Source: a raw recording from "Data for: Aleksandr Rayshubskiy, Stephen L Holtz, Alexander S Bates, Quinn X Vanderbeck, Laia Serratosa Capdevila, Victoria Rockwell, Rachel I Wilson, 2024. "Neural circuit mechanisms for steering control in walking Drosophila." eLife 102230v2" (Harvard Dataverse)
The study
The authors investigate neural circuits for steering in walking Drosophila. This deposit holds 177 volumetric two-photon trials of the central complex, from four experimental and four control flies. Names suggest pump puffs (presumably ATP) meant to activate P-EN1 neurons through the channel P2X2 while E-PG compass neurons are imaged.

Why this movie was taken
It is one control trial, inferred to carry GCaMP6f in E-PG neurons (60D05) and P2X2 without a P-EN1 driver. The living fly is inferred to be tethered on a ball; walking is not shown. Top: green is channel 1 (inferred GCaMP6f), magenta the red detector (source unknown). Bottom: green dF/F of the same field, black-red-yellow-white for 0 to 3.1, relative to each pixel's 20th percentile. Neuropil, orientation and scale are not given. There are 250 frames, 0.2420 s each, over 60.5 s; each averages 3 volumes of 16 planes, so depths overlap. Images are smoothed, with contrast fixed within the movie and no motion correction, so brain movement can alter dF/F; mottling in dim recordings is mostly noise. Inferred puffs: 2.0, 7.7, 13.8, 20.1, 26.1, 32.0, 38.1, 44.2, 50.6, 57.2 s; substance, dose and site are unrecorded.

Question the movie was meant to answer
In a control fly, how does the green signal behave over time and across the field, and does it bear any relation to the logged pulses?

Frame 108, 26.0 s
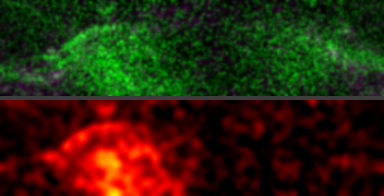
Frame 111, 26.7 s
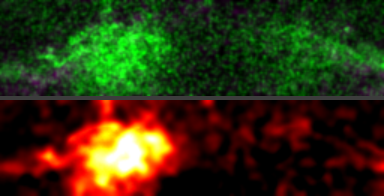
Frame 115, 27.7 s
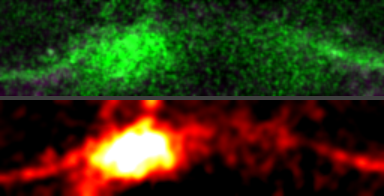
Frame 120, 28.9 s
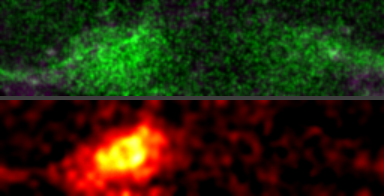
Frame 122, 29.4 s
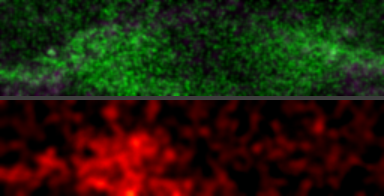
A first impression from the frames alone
A one-sided E-PG patch lights lateral fibres on both sides, with the far strand peaking later than the near one. Seen: at 26.7 s the strand on the patch's own side is already bright and the opposite one is only a faint line. By 27.5-27.7 s both are bright. At 28.9 s a weak near-side strand remains while the far one is almost gone. The opposite flank gains little, so there is no second bump. Established: E-PG cells in neighbouring ellipsoid-body wedges project to alternate brain sides. Inference: as the bump shifts toward the dim middle, the balance between cells projecting left and right may change, so output to the two sides need not rise together. If these strands run to the galls, the compass output could carry a changing left-right difference that depends on bump position. Depth overlap and slight focus change are the main alternatives.

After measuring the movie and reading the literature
Compass patch lights fibres toward both brain sides
When the fly's internal compass lit up as one patch on one side of the image, thin fibres running out of both sides of the picture brightened with it, but the reported delay of the far fibre could not be shown.

First, what could not be tested: single planes, unaveraged volumes and the endpoints of the strands. Each frame averages 3 volumes of 16 planes, so fibres at different depths merge, and timing finer than about 0.24 s is lost.

In this control fly one bright patch forms on the left of the image at about 26-29 s, and fibres leaving the field on both sides brighten with it. Near strand reaches z 8.2, far strand z 9.3; local background and the right flank stay nearly flat and red shows only isolated frames near z 2. Projection alone is unlikely to make the far strand bright, though it can add patch light to the near one. Both strands follow one patch in 4 of 6 movies, 3 of 5 flies; fly01 was unclear and fly03 too dim.

The reported order is not established. The bright near-side object at 26.7 s includes a separate looped branch that fades as the strand rises. The left tissue moved about 2 px at frame 110, just after the logged pulse, and the near strand was displaced until frame 113. A fixed strip then shows the far strand ahead, but it under-reads the displaced near strand; a ridge-following measure shows the near strand ahead (0.49 against 0.36 of peak). Peak-time intervals run from -0.48 to +0.48 s in all three definitions, and cross-correlation favours the far strand by one frame. Across 8 left-patch events the far strand was later in 3, earlier in 3 and equal in 2. The far strand does fall about 0.3 s earlier in this one event, but two of three intervals include zero.

The ordinary reading is that a bump covers neighbouring wedges whose E-PG cells serve both sides. Anatomy papers place E-PG outputs in bridge and gall, and the connectome paper says one bump is carried to left and right bridge. That these strands are E-PG fibres to the galls is inferred.

A left-right balance that depends on patch position is a lead only. Left-minus-right maps match between 2 of 2 fly17 trials (r=0.87), but this is one fly under P-EN1 stimulation, its strongest left point in one trial lies on branches, fly02 looks as bleed would, and the simple position test was null in 3 of 5 movies.

The source paper analyses eight ellipsoid-body sectors and bump position; no passage read reports strands. In sum: bilateral lighting is seen and expected; the delay is not shown; the cause is untested.

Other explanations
1) Movement or focus makes the strand brightening: about 0.07. The measured shift was over by frames 111-113, strands peaked at 114-117, and red did not rise in a sustained way. Depth shift cannot be tested in a projection.
2) Scatter or depth overlap: about 0.05 for the far strand (flat local background and right flank); more plausible for the near strand close to the patch.
3) True near-to-far delay: about 0.1. For: ridge measure at frame 111 and its half-rise (+0.15 s). Against: other two definitions, cross-correlation, and 3/3/2 of 8 events.
4) Position-dependent left-right balance: about 0.25. For: L-minus-R pixel maps exceed circular-shift nulls in 4 of 4 movies tested (p<=0.02) and match between 2 of 2 fly17 trials (r=0.87). Against: simple position test null in 3 of 5 movies (main p 0.74, fly17 p 0.46 and 0.81; positive in fly02 p<0.005 and fly01 p 0.014); one fly for the repeat, driven by P-EN1 stimulation; fly02 is same-sided, as bleed would give, with its L peak at the ring's left edge; in fly17 trial 02 the strongest L point (287,23) lies at right-hand branches, not clearly in the ring; the main-movie map is dominated by few events.
5) Non-E-PG fibres in the driver: about 0.1, not testable here.

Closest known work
Nearest: PMC9477501 (opened, passages): E-PG wedges map to left and right bridge, so one bump becomes two sided copies, citing Green 2017 and Turner-Evans 2017; the gall hosts recurrent E-PG links. Same principle; differs in output site. Left as new: activity seen on both lateral strands from one patch, a new view of a known arrangement.
PMC6283239 (opened): E-PG named as wedge cells with outputs in bridge and gall; anatomy only.
PMC6278638 (opened): R60D05 labels E-PG neurons joining ellipsoid body, bridge and gall; anatomy only in the passages read.
PMC5306390 (opened): model of E-PGs outputting to bridge and gall; no gall measurement in passages read.
PMC5529380 (opened): wiring model, not about strands.
PMC4407839 not available; alternation of neighbouring wedges between sides is established knowledge here, not checked in print.

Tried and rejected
Background-subtracted dF/F of the far strand: baseline 0.017 gave meaningless values up to 15.7. Fixed-strip order at frame 111 (near 1.6, far 3.8): withdrawn as evidence that the far strand leads, because the near strand was displaced. One-dimensional bump position against L-R: null in main and fly17, positive in fly02 and fly01. Event lags: mixed in sign. Circular-shift p values are approximate because signals are slow and events few. Tests not run because the data do not allow them: unaveraged volumes, single planes, depth correction, anatomical tracing.

